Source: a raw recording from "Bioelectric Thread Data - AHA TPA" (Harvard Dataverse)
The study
Bioelectric threads are fibrin threads seeded with human iPSC-derived cardiomyocytes (WTC-GCaMP6f line), meant to carry excitation between pieces of heart tissue. The collection was made to test them in culture, between engineered tissues and in a perfused rat heart.

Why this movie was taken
It is one of repeated, non-independent trials on one preparation, a thread (crossbar) bridging two linear engineered heart tissues (upright bars), day 2 of coupling. The mould was rotated so that the tissue not paced in earlier trials is stimulated; that it is now at left is inferred. Several trials share this caption. Trigger: 12 pulses, first at 0.29 s, then every 0.667 s (1.5 Hz); a stimulus does not imply a response. Left panel: raw fluorescence of the voltage dye di-4-ANEPPS (per the data dictionary), grey. Right panel: -dF/F, 0-5%, black-purple-orange-pale yellow; bright = depolarised, against a running 2 s resting baseline, lightly smoothed, damped in dim areas. 409 frames of 20 ms, each averaged from 1 ms frames, 0-8.18 s, the whole recording; faster events are blurred. Pixel size unknown. Motion is not corrected: flicker at edges and texture may be movement, and glow beside tissue scattered light. Use of a contraction blocker is not recorded.

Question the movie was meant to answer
When one tissue is paced at 1.5 Hz, where and when does the voltage signal change in the two tissues and the thread, and how do those changes relate to the stimuli?

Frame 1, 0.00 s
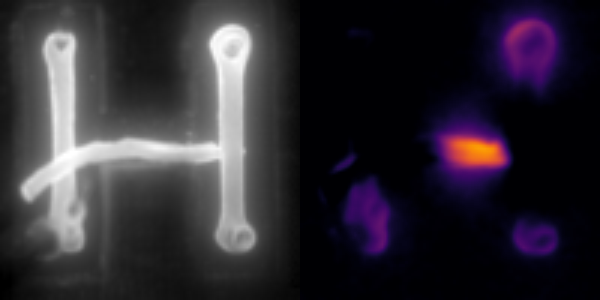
The system is three pieces of human cardiac muscle: two linear engineered tissues, each anchored by its ends, and a fibrin thread seeded with iPSC-derived cardiomyocytes that lies across one tissue and abuts the other. In such cells, Na+ and Ca2+ currents drive the upstroke, K+ currents repolarise, and gap junctions pass current to neighbours. iPSC-derived cardiomyocytes often also fire on their own, because weak IK1 leaves their resting potential unstable [PMC6990378]. Pacing one tissue, inferred to be the left, tests whether excitation crosses two junctions, tissue to thread and thread to tissue, after only two days of contact; contact alone does not establish gap-junction coupling.

The preparation is already active, 0.29 s before the first pulse. Cardiomyocytes in the thread segment nearest the right tissue are strongly depolarised, while the rest of the thread and both tissue shafts are near baseline. This trial's listed stimuli cannot have caused that. The segment may be beating spontaneously, or it may hold a wave that entered the thread earlier, perhaps from pacing already running; one frame cannot tell these apart. Its sharp limit at the right tissue could mark either block or delay there. The fainter signal at the anchored ends of the right tissue and the lower end of the left could be the late part of a response or movement.

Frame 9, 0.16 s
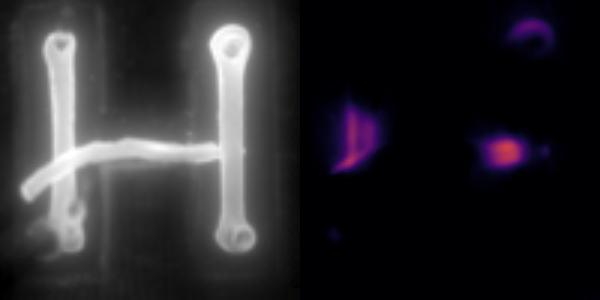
The thread's cardiomyocytes are repolarising in sequence, not all together. The voltage signal dims and its trailing edge moves steadily toward the right tissue, while its leading edge creeps forward only as far as that tissue's near margin. Rather than a fixed focus in that segment, this looks like the tail of a slow wave that ran along the thread toward the right tissue before recording began, though a gradient in action potential duration could add to it. The right tissue's shaft is still quiet, so the wave is either held up or blocked at this junction; these frames cannot yet say which.

The first pulse is still to come, yet the left tissue depolarises where the thread crosses, and the front climbs the shaft over about 100 ms as the faint signal at the lower end fades. A front that climbs in order is better explained by a travelling wave than by contraction shifting the tissue, although movement may add to the brightness along its edges. The right tissue's ends also fade, the lower one completely.

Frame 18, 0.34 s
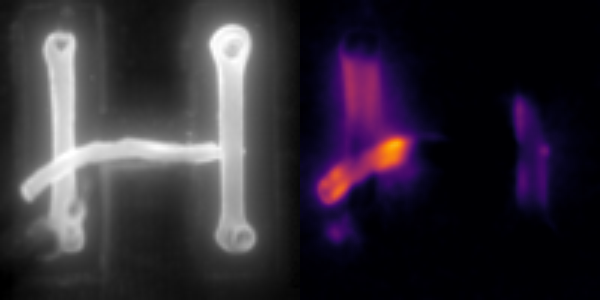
A slow wave of depolarisation is now spreading away from where the thread crosses the left tissue, and it began before the 0.29 s pulse, so that pulse did not start it. The left tissue's cardiomyocytes activate progressively up the shaft. The thread brightens at the crossing, then both toward its free end and toward the right tissue, while the tissue and thread near the crossing start to dim, as in a repolarising tail. This ordered spread is what depolarisation, not movement, would produce. Because the shaft led the thread, current probably passed from tissue to thread, although a shared source at the crossing is possible. The pulse adds no visible new activation site by 0.34 s.

As the earlier thread wave fades at its far end, the right tissue shows faint signal at the junction that lengthens up and down its shaft. This favours delayed transmission over block, though the weak signal could include movement.

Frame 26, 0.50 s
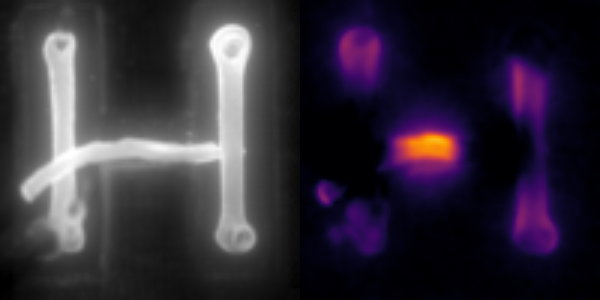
Two travelling waves are running their course, and the right tissue confirms that its junction with the thread transmits. Its cardiomyocytes activate outward from the thread junction: the signal reaches the lower anchored end by 0.48 s and nears the upper one, while the shaft beside the junction dims. A wave that splits and moves both ways from that contact is hard to explain by movement and supports thread-to-tissue transmission, probably through gap junctions.

The newer thread wave continues steadily toward the right tissue but has not arrived. Repolarisation follows its front, so only a short band is depolarised, consistent with slow conduction. The branches into the left tissue's upper end and the thread's free end fade from the crossing outward, as expected where excitation runs out of tissue.

Faint signal also appears at the left tissue's lower end by 0.48 s, about 190 ms after the pulse; late spread, a delayed response or movement could explain it. No clear capture is visible.

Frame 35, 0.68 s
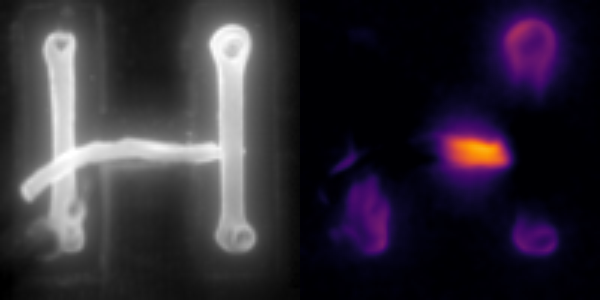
The thread wave has reached the approach to the right tissue, its front and repolarising tail advancing at similar speeds, so the depolarised band stays short. The right tissue has not responded to this wave: its remaining signal is the previous one finishing, entering the upper anchored end from about 0.56 s while the lower end repolarises. That later arrival continues the outward spread from the junction.

In the left tissue, the faint lower-end signal strengthens and extends up the shaft toward the crossing, where a thin strip appears from about 0.60 s. This favours a new wave running upward from the lower end, although the strip could be movement. It also revises my "shared source at the crossing": the lower end probably leads.

The whole pattern now closely resembles that at 0.00 s, a cycle near the 0.667 s pacing interval. One repeat cannot separate capture from spontaneous beating at a similar rate; activity before the first listed pulse still argues against it starting the rhythm, unless earlier pacing did.

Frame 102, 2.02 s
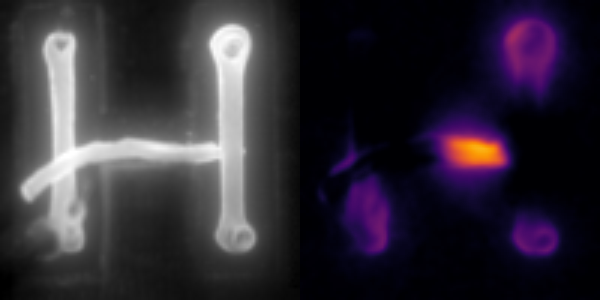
The preparation is beating in a stable one-to-one rhythm with the pulses. Its state at 0.68, 1.34 and 2.02 s is almost identical, each about 0.4 s after a pulse, so period and phase have held within roughly a frame. Capture now looks more likely than chance similarity of a spontaneous rhythm, though only a rate change or a pause would prove it. I therefore soften my objection from activity before the first pulse: pacing may already have been running before recording.

The left tissue's lower end leads. After the 1.623 s pulse it lights by about 1.84 s. In the preceding beat its signal fades as the crossing brightens (1.42 s); the upper shaft follows (1.52 s), then the thread (1.60 s), supporting tissue-to-thread transmission. The thread takes most of a cycle to conduct, so the right tissue's activation near 1.60 s probably derives from the 0.29 s pulse, nearly two intervals earlier. No beat visibly drops at either junction.

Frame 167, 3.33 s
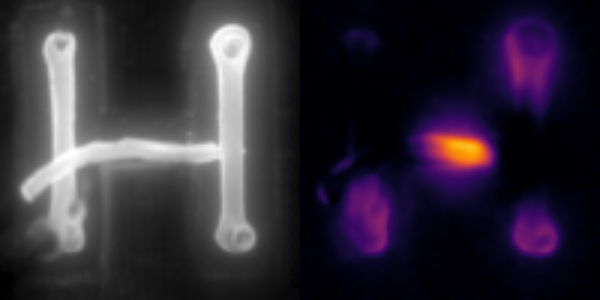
The rhythm holds through two more cycles, but the thread is slipping slightly behind. The preparation looks almost the same at 2.65 and 3.33 s, both about 0.37 s after a pulse. The thread wave lags its 2.02 s position partly because this view falls about 20 ms earlier in the cycle and partly because it starts later: the left shaft above the crossing activates every 0.67 s, while the wait until the thread lights beyond the crossing has grown from about 0.18 s in the first cycles to 0.21 s. Thread cells that have not fully recovered between beats could respond ever later in this way. Excitation completes its route each time, which supports capture without proving it.

The far junction also delays it. The thread's front advances steadily and reaches the right tissue's margin by about 2.8 s, but that tissue shows only a small spot at 2.91 s and spreads along its shaft by 2.99 s. This pause of roughly 100 to 200 ms is probably source-sink mismatch: a thin thread with few new gap junctions must charge a larger tissue. Weak early signal hidden by scatter could exaggerate it.

The left lower end is half-risen at about 3.17 s, some 0.21 s after the 2.957 s pulse. The fainter glow there from about 2.97 s rises with the thread's free end alongside, so it is probably scattered light or movement rather than an earlier response.

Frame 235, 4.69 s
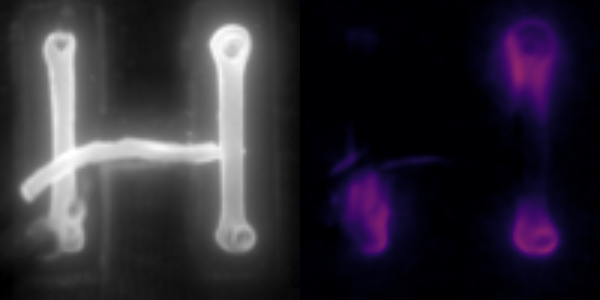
The thread has dropped a beat: excitation passed beneath it in the left tissue but did not enter it, so one-to-one transmission no longer holds. The left tissue's wave climbs from the crossing at 4.09 s into the upper end by 4.53 s, yet neither thread arm carries the usual bright band afterward, and by 4.69 s the approach to the right tissue is dark. The thin lines left along the thread's margins do not travel as a wave, so they are probably movement, perhaps altered by a missed contraction.

The failure lies at the tissue-to-thread junction. Incompletely recovered thread cells or marginal coupling could each cause it, and these frames cannot separate them.

The right tissue still completes its response to the preceding thread wave, from the contact at 4.27 s to both ends. The left lower end reactivates by 4.53 s, after the 4.29 s pulse, so its rhythm does not depend on the thread. If the right tissue depends on it, its next beat, due near 4.95 s, should be missing.

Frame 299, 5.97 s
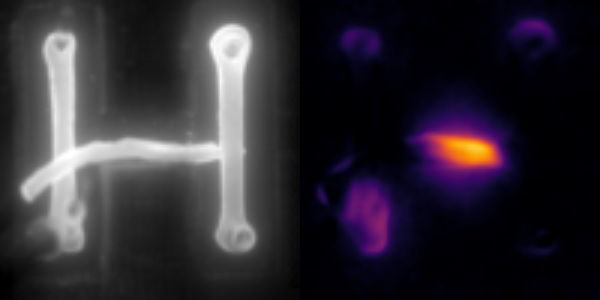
Transmission has resumed after one dropped beat, and the right tissue's rhythm depends on the thread as predicted. Its missed activation falls between the frames shown, but at 5.29 s both its ends are dark, whereas at the same phase here, 5.97 s, they still carry the fading tail of a response. The left tissue keeps its rhythm throughout.

The first thread wave after the pause already touches the right tissue at 5.29 s, while the next is still short of it at 5.97 s, though viewed slightly later after its pulse. The right tissue fires from the contact at about 5.40 s, and its shaft activates about 1.05 s after its previous activation rather than 1.33 s. Rest speeds every step. The wait from left shaft to thread falls from 0.23 to 0.10 s, the run along the thread from 0.37 to 0.31 s, and the passage from the thread's end into the right shaft from 0.42 to 0.31 s. Rested cardiomyocytes, with more Na+ channels recovered, probably both admitted and conducted that wave faster. This favours incomplete recovery, acting on marginal coupling, over poor coupling alone, and resembles Wenckebach-type block. The delay into the right tissue shortens but does not vanish, so source-sink mismatch there remains likely, eased by recovery.

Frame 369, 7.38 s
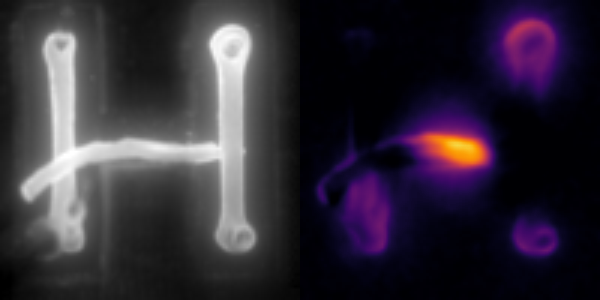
The thread is falling progressively behind the left tissue after its dropped beat, strengthening the Wenckebach-type reading. The left tissue holds its place in each pulse cycle, and its lower-end wave nears the crossing at 6.70 and 7.38 s. The thread's front, however, sits at about the same point at 6.70 s as at 5.97 s although it is viewed about 60 ms later after its pulse, and slightly further back at 7.38 s. The right tissue follows, with more late activity left in both ends each time.

Most of the growing delay arises at the crossing. The wait between left shaft and thread lengthens from 0.16 s for the wave seen at 5.97 s to 0.20 and then 0.26 s, while the run along the thread stays near 0.37 s. In the latest cycle the left shaft is lit above the crossing by 6.86 s, but the thread only begins to light by 6.96 s and spreads both ways by 7.04 s. Shorter recovery probably leaves fewer Na+ channels available in the thread cells that must fire first. The passage into the right tissue lengthens a little too, so that junction also appears sensitive to recovery. No second block is visible yet, but continued lengthening would make one likely.

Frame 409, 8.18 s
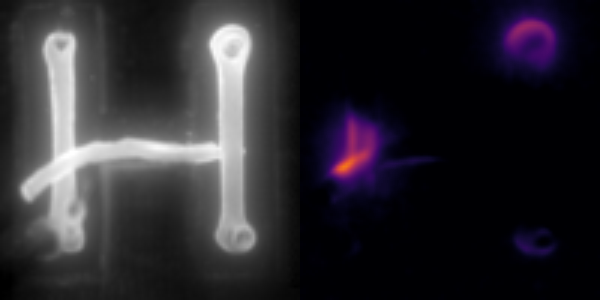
The thread drops a second beat, as its growing lag suggested. The left tissue's wave climbs from the crossing at 7.52 s to the upper end by 7.92 s, but no band enters either thread arm; only faint marginal lines remain, probably movement. Left-tissue waves pass the crossing about five cycles apart at the two failures, with four conducted waves between, so this is 5:4 Wenckebach-type block.

By 8.18 s the thread is bright at the crossing while the left shaft is lit only just above it, whereas at 6.86 s the shaft was lit and the thread was not. Recovery during the pause has shortened the junction delay, favouring incomplete recovery at a marginally coupled contact.

The right tissue answers the last thread wave, from a spot at 7.64 s to both ends by 8.04 s; its expected missed beat falls after the recording. The left lower end again lights after the last pulse, at 7.627 s, but the recording stops before any pacing pause could prove capture.

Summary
Excitation travels in one direction through three muscles in series. The left tissue's lower end leads, half-risen about 0.20 to 0.23 s after each of the 12 pulses. A wave climbs to the crossing, continues up the left shaft and enters the thread, spreading both ways. The thread takes most of a cycle to carry it across. After roughly 100 to 200 ms at the far junction, the right tissue activates from the contact toward both ends. Current probably passes through gap junctions.

From 0 to about 4 s, this ran one-to-one, but the wait between left shaft and thread crept from 0.17 to 0.23 s. Between 4.09 and 4.69 s, a left-tissue wave passed the crossing without entering the thread. Transmission resumed near 4.9 s with a wait of only 0.10 s, which lengthened to 0.16, 0.20 and 0.26 s before failing again between 7.52 and 7.92 s. By 8.18 s the thread was bright at the crossing again. Wenckebach-type block at the tissue-to-thread junction fits best. My 5:4 ratio describes only the second run, because the first carried at least seven thread waves.

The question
The movie answers this largely. Where and in what order is clear: left lower end, crossing, left upper shaft and thread, then right tissue. The left tissue keeps the pulse period throughout, favouring capture. The thread and right tissue do not always follow: the thread misses two beats (4.69 and 7.92 s), and the right tissue misses the response due after the first, with about 1.05 s between its activations instead of 0.67 s.

Cause is less certain within this recording. Activity precedes the first listed pulse (0.00 s), and no pause or rate change tests capture. Companion trials on this preparation help. At 0.5 Hz the left lower end answered each pulse after about 0.18 s with no beats between, and an unpaced trial beat irregularly, 0.9 to 3.8 s apart. Capture is therefore very likely, and the early activity probably reflects pacing already running, since it keeps the pulse phase. Matching each right-tissue activation to a pulse is inferred, because the route takes nearly two cycles.

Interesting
First, block occurs where the larger tissue should easily drive a thin thread, not at the thread-to-tissue contact, where a small source meets a large sink and failure is usually expected [PMC4217357]. Sparse contact or slowly recovering thread cells could explain this. At 0.5 Hz the companion trial crossed one-to-one with a wait of only 0.07 s, which favours slow recovery acting on a marginal contact. I am confident of the site, less of the cause. Pacing the thread directly and staining connexin-43 at both contacts would test it.

Second, block came sooner the second time: at least seven waves crossed before the first failure, but four before the second. Three companion trials at 1.5 Hz also began with a long run and a wait near 0.16 s, failed one cycle later than here, and then lengthened faster. Whatever changes within a recording thus recovers between them, which argues against lasting deterioration; a reversible effect of light, or a rhythm not yet settled, could explain it. Confidence is low. Longer recordings at several light doses would test it.

Third, the first thread wave after the pause is about 5 to 10% brighter than the one before it at most points along the thread, and about 10 ms briefer. Better Na+ channel recovery could make its upstroke larger and more synchronous, though the running baseline or movement could contribute. Confidence is low. Programmed pauses with contraction blocked and the original 1 ms frames would test it.

